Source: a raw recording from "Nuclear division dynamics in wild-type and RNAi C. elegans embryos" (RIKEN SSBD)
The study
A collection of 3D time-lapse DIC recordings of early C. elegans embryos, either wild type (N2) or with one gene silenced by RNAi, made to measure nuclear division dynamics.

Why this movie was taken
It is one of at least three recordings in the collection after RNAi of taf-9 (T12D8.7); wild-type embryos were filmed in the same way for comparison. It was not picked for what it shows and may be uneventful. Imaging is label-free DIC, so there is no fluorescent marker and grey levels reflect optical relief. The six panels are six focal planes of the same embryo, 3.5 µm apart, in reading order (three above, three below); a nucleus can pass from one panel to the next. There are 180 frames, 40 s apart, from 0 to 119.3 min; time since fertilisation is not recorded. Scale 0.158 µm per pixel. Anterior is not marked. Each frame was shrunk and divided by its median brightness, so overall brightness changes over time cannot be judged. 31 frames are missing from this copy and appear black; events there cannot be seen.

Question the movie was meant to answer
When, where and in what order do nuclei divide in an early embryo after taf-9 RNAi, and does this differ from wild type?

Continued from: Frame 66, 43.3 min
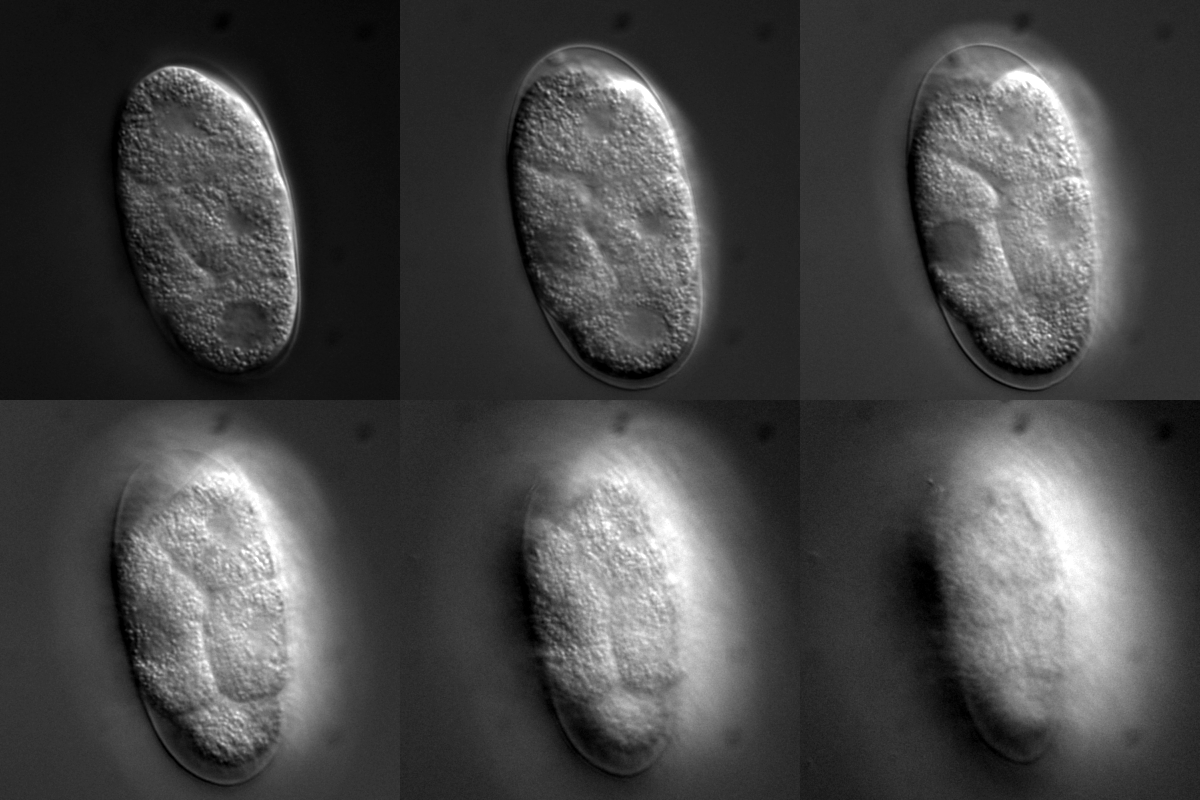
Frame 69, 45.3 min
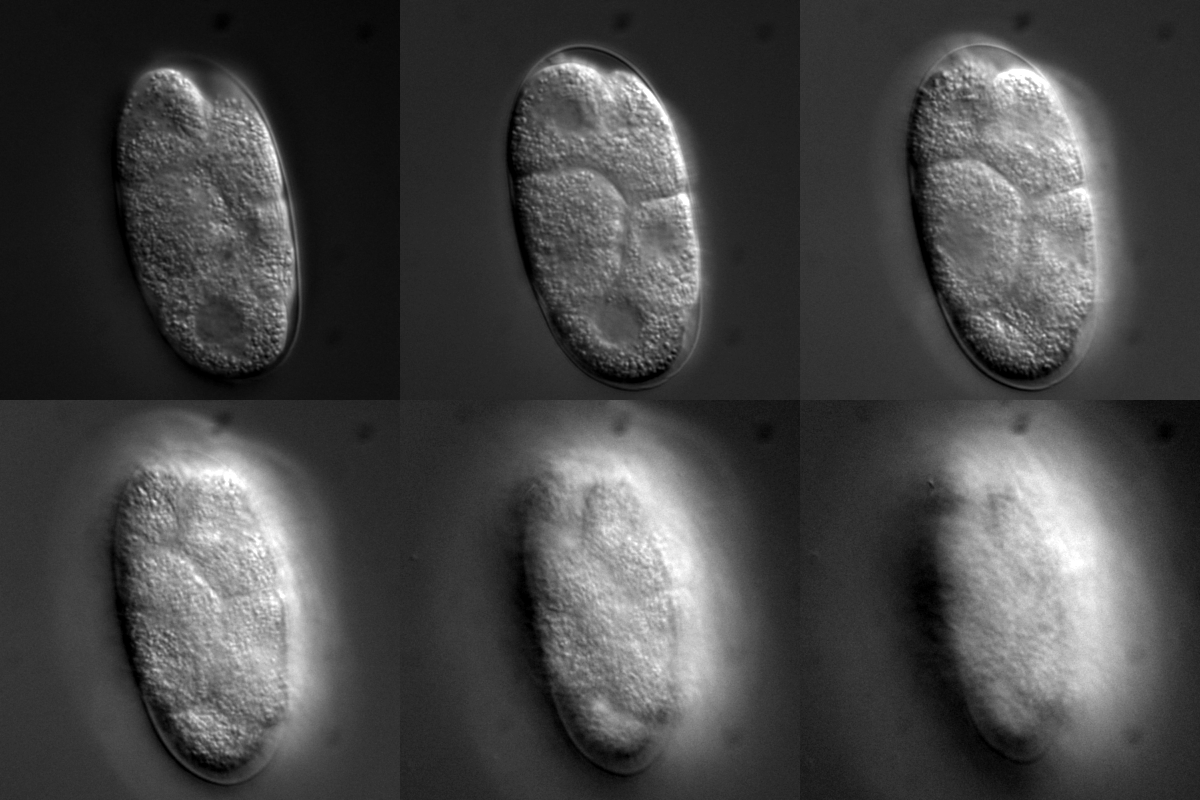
ABa is now in cytokinesis, and EMS has begun to follow it into mitosis. A cleft opens at the anterior end from about 44.0 min and deepens by 45.3 min, separating two lobes that each contain a clearing; the EMS-side lobe is prominent in shallow planes and the other extends deeper. This supports the oblique spindle inferred earlier, though full separation is not shown. ABp's clearing stays near the dorsal flank, and no furrow is yet obvious there.

EMS's nucleus is distinct through 44.7 min, then becomes a broad, hazy clearing by 45.3 min, so its envelope has probably broken down about 3–4 min after those of the AB cells. P2 keeps a round, sharply bounded nucleus, giving the wild-type order AB cells, EMS, then P2.

EMS also bulges into a smooth dome against ABa and spreads across the shallow planes, probably through mitotic rounding plus continued rolling. taf-9 RNAi still shows no evident timing defect.

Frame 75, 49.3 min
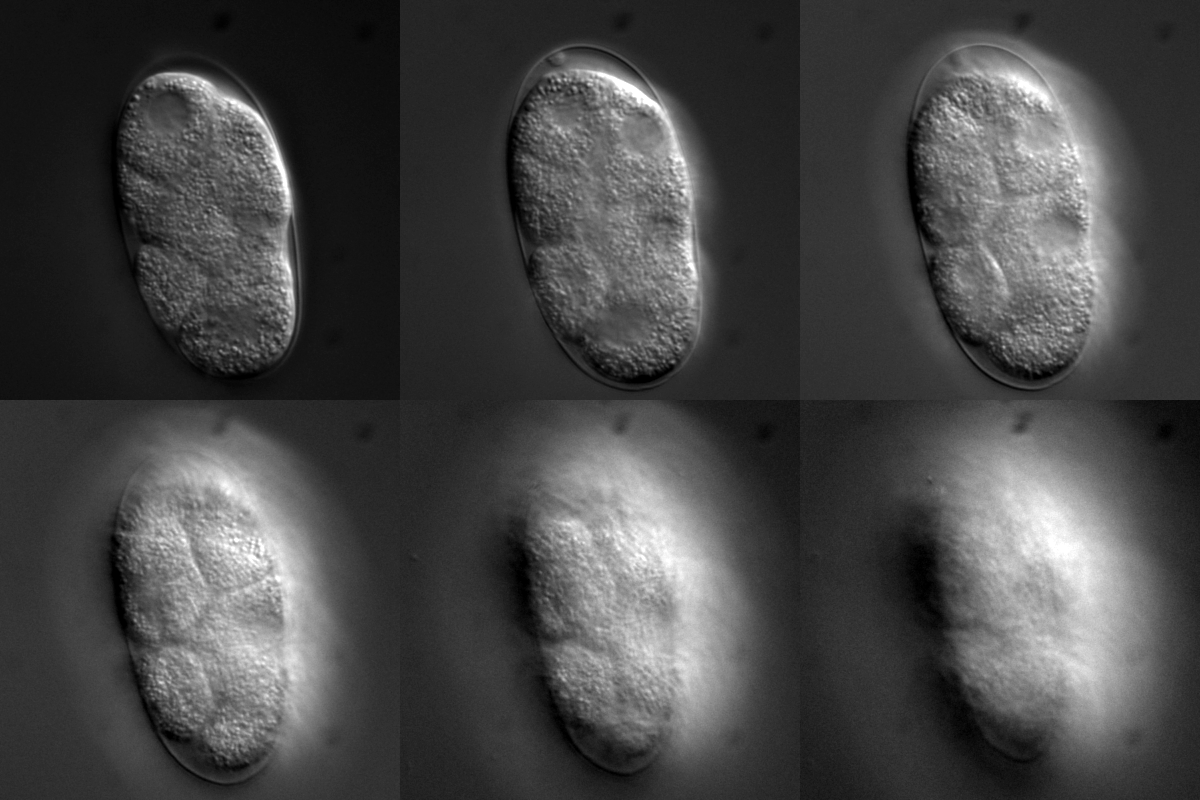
EMS is now dividing lengthwise into an anterior MS and a posterior E, the future gut founder, and P2 is entering mitosis behind it. EMS stretches along the long axis by 46.7–48.0 min. A shallow ventral notch at 48.0 min deepens by 49.3 min, setting off a rounded cell beside P2, probably E, about 4 min after EMS's envelope broke down. Complete closure is not shown in every plane. In wild type, Wnt and Src signals from P2 orient this spindle, so its direction suggests that P2–EMS signalling works after taf-9 RNAi, though it does not prove gut specification.

ABa's daughters, ABal and ABar, have re-formed round nuclei, clear by 48.0 min, and the anterior cleft has largely closed by 49.3 min, so that division looks finished. ABp's daughters remain hard to assign. P2's sharp nucleus turns into a hazy, irregular clearing between 48.0 and 49.3 min, probably envelope breakdown, roughly 3–4 min after EMS. The AB, EMS, P2 order still looks wild type.

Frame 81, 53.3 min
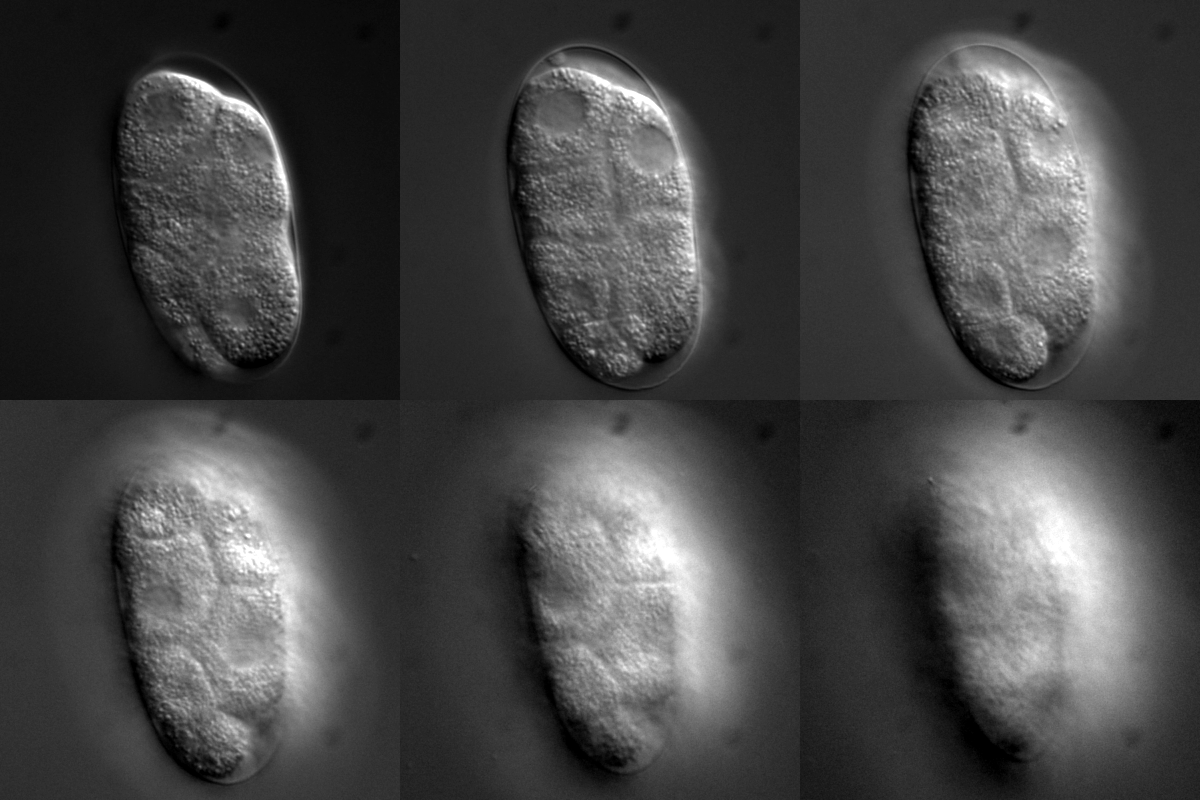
P2 is now dividing unequally, bringing the embryo to about eight cells. Its hazy clearing shows no obvious furrow through 50.0 min. Between 50.7 and 51.3 min a cleft then cuts in at the posterior end, setting off a small lobe, probably P3, from a larger dorsal cell, probably C. That is about 2–3 min after envelope breakdown. A round nucleus reappears in C by 52.7–53.3 min, though the abscission itself cannot be resolved. P3 lies against E, matching wild type, where P2's polarity reverses so that its germline daughter forms ventrally beside the gut precursor.

E's nucleus is clear and round, so EMS's division is probably complete. The ABal and ABar nuclei have enlarged and sharpened, probably through import, and the cleft between these cells reopens from 52.7 min without any sign of new mitosis. Rounded clearings deeper on the dorsal side probably include ABp's daughters.

Division order and asymmetry still look wild type; E's next cycle length will test taf-9 loss better.

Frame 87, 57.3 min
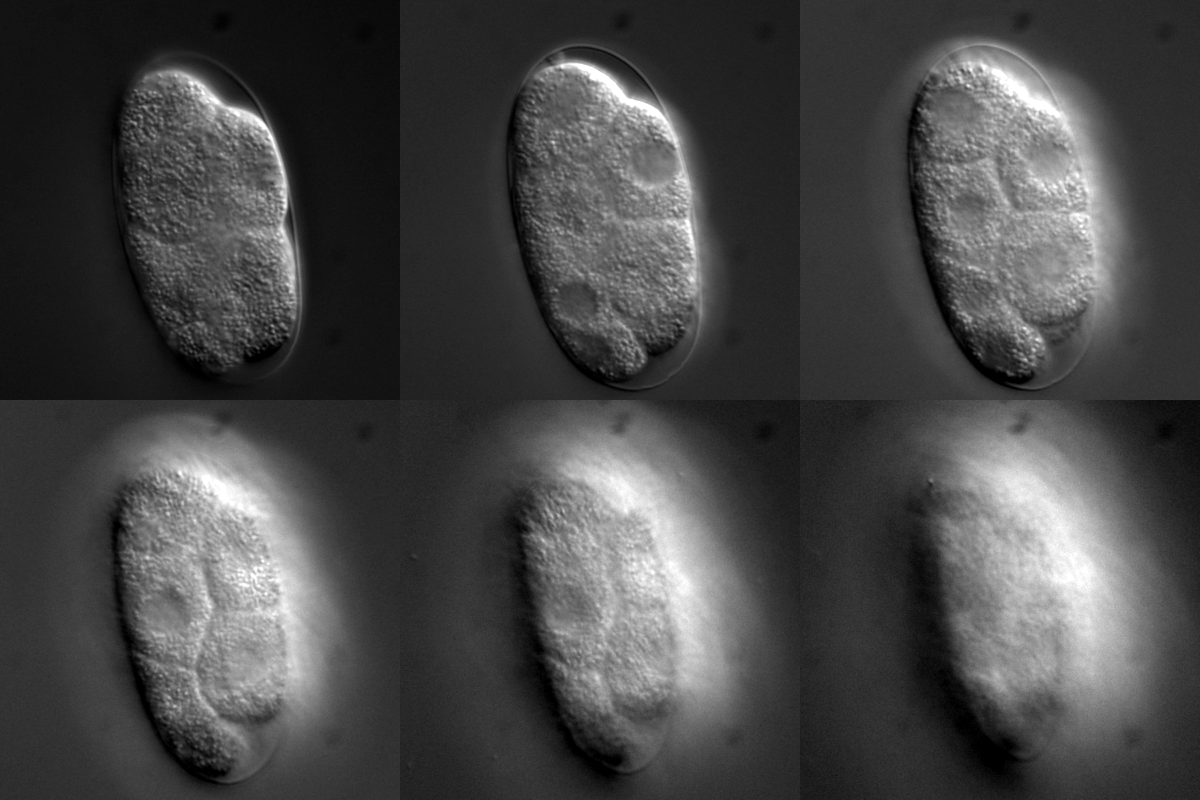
The roughly eight-cell embryo is mostly between divisions, and its cells are repacking rather than cleaving. The anterior AB daughter on the MS–E side keeps a smooth nucleus, but this shifts about one focal plane deeper, while its sister's nucleus stays round and sharp. A nucleus along the same flank, probably MS's, becomes distinct from about 54.7 min, and E's remains crisp beside P3. No new furrow forms.

The posterior dorsal cell rounds into a smooth dome, and its clearing looks broader and hazier by 56.7–57.3 min. It may be an ABp daughter approaching envelope breakdown, but its identity is uncertain and a depth shift could look similar. C's shallow nucleus also fades from view, probably moving out of that plane. Adhesion and cortical tension probably drive these rearrangements.

AB daughters normally divide next. About 16 min after their mothers' envelope breakdown, intact anterior nuclei do not yet indicate a taf-9 delay.

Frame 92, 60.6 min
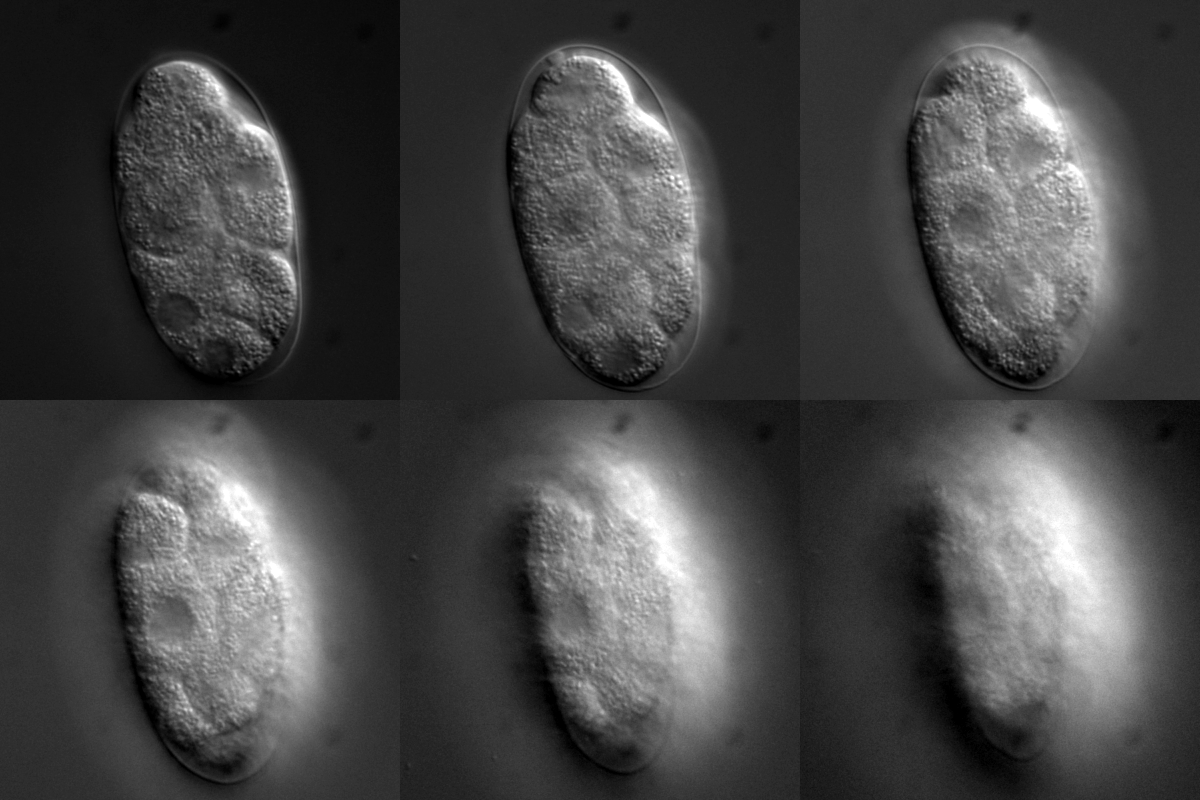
The AB daughters have entered their next mitosis, and at least the two anterior ones are now dividing. The sharp nucleus of the AB daughter on the dorsal flank dims at 58.0 min and is a diffuse clearing by 59.3 min, indicating envelope breakdown about 17 min after the AB cells' last one. By 60.6 min new clefts set off separate lobes at the anterior end and on the MS side, while the dorsal flank shows two cells, each with a clearing, where one stood. Abscission is not resolved.

The posterior dorsal dome loses its simple outline, as expected if it is an ABp daughter dividing too, but this stays uncertain. The embryo is probably approaching twelve cells.

MS, E and P3 keep intact nuclei, so AB descendants still lead. E's nucleus shifts shallower, probably because dividing neighbours push it or the embryo rolls. Normally, maternal regulators set these lineage clocks; the near-synchronous AB round gives no clear taf-9 delay. MS and E come next.

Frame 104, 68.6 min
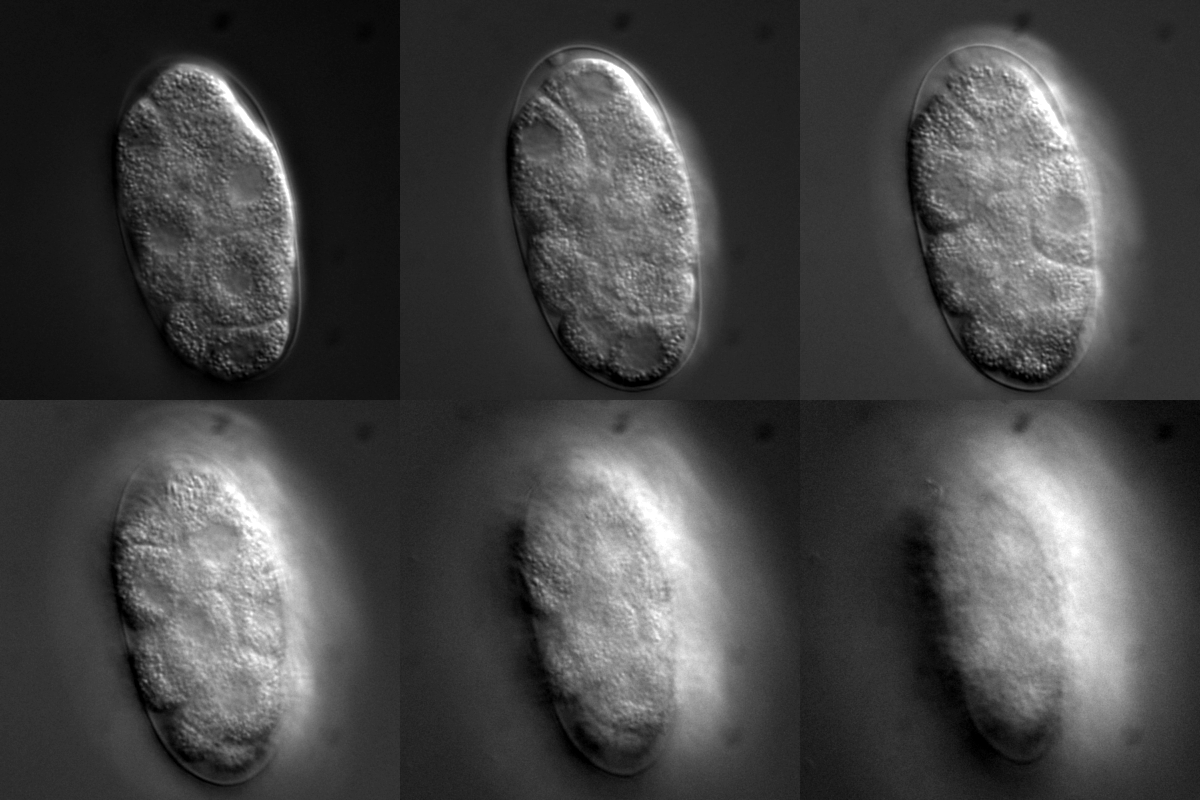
MS and then E have divided or are dividing, while the eight AB descendants expected after the last round return to interphase. MS keeps a round nucleus at 63.3 min. It becomes hazy by 64.6–65.3 min and is replaced by an elongated clearing by 66.0 min. E's sharp nucleus persists through 66.0 min but is gone by 67.3 min. Their envelopes therefore probably broke down about 20 and 22 min after EMS's. By 68.6 min E has been cut along the long axis: a larger part lies anteriorly, and a small granular cell, probably Ep, is set off against P3. Two smaller clearings along MS's flank may be its daughters.

Smooth nuclei re-form in the anterior and dorsal AB cells, and the anterior clefts flatten as adhesion probably spreads their contacts. A nucleus rising into a shallower plane in the anterior ventral cell is probably an AB descendant's. P3 retains its nucleus; the faint clearing newly visible beside it lies in the small granular cell and is probably Ep's re-forming nucleus.

AB, MS, E, with P3 still waiting, matches wild type. The next cycle, in Ea and Ep, is the better test of taf-9 loss: in wild type it is lengthened by zygotic WEE-1.1, switched on through P2–EMS signalling (PMC4152275).

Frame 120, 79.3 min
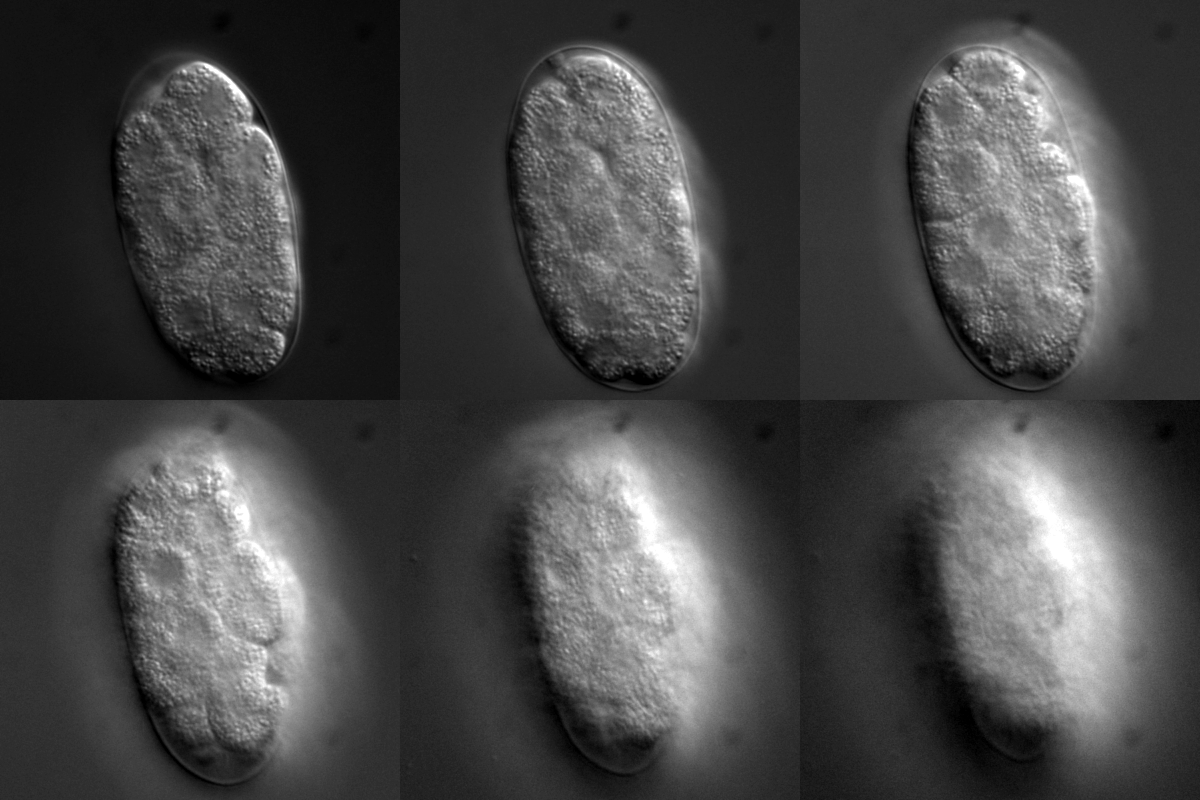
The AB lineage has grown through interphase and is now entering its next mitosis, probably going from eight cells toward sixteen. From 70.6 to 77.3 min the anterior and shallow nuclei become large, round and sharp, as nuclear import would produce. Several disappear into granular haze between 77.3 and 79.3 min, indicating near-synchronous envelope breakdown about 20 min after their last one. New clefts set off rounded lobes at the anterior end and along one flank, probably from mitotic rounding and some early cytokinesis.

Other lineages keep separate clocks. The two adjacent clearings at the posterior end at 70.6–72.0 min belong to different cells: P3's nucleus and, in the small granular cell beside it, the re-formed nucleus of Ep. Ea's nucleus re-forms just anterior to it, near the ventral surface. C, the large shallow cell on the dorsal posterior side, loses its nucleus between 70.6 and 71.3 min, so it has probably entered mitosis about 4 min after E. P3's nucleus blurs from about 76 min and is lost by 78.0 min, about 28–29 min after P2's, and a terminal notch at 79.3 min is probably its furrow. Deeper mid-ventral nuclei, probably MS daughters, stay intact, as do Ea and Ep.

The near-synchronous AB round and the C and P3 order show no clear taf-9 delay. How long Ea and Ep now pause remains the key test.

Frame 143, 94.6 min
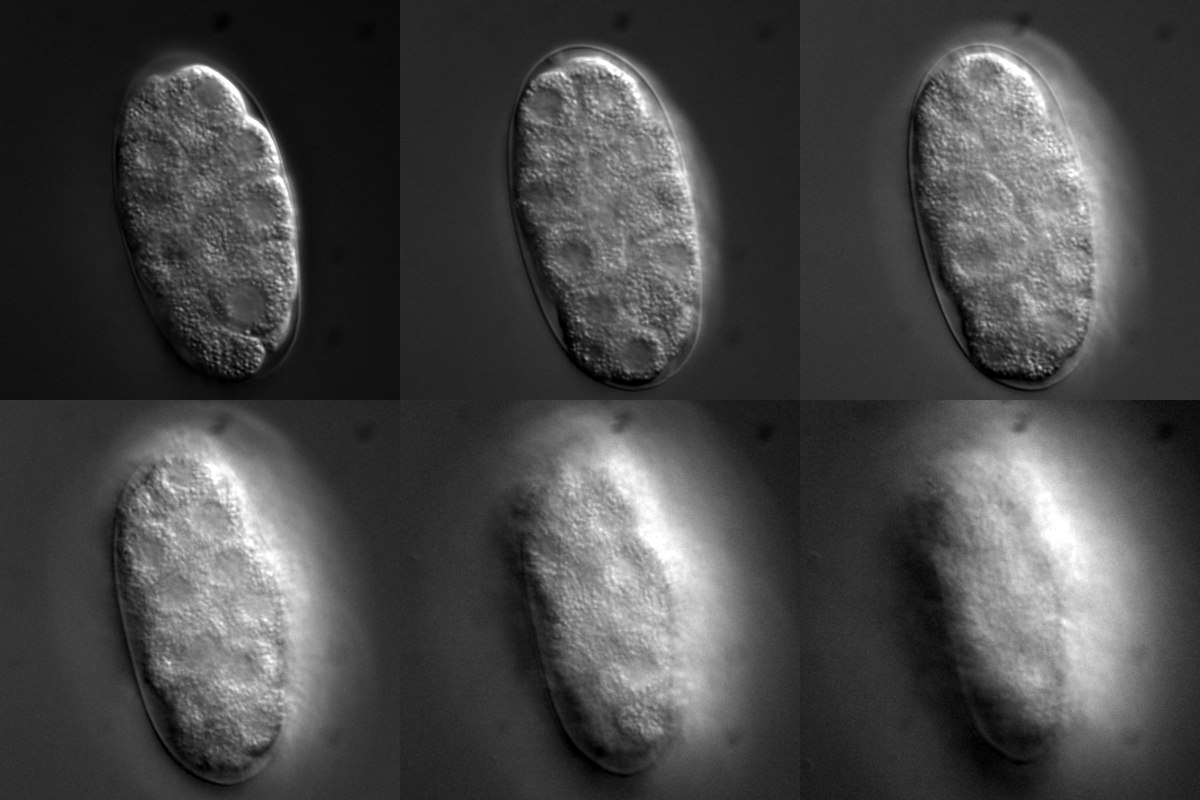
The AB round has finished, probably giving sixteen AB cells in an embryo of about 26 cells that is mostly back in interphase by 94.6 min. Small round nuclei are visible in some anterior cells by about 81 min and in more by 84.6 min, then enlarge, with no sign of another AB mitosis yet.

At the posterior pole, P3 divides: the notch becomes a cleft between two lobes, and each re-forms a nucleus by about 84–87 min. The smaller lobe, beside Ep, is probably the germline cell P4 and the larger one D. The large round nucleus on their dorsal side is probably a C daughter's, since it arises where C divided.

Two mid-depth ventral nuclei, probably MSa and MSp, stay sharp through 86 min and are lost by 89.3 min. They therefore enter mitosis about 23–24 min after MS and 10 min after the AB cells, close to the wild-type MS-daughter cycle of 24 min (PMC4152275).

The nuclei of Ea and Ep can be followed from E's division and are both still crisp at 94.6 min, about 28 min after E's envelope breakdown. They have therefore outlasted the MS daughters, as in wild type. Ep has left the pole surface as P3's daughters spread, and a space opens along the posterior ventral flank. This could be early gastrulation, though internalization is not proven. No taf-9 defect is evident.

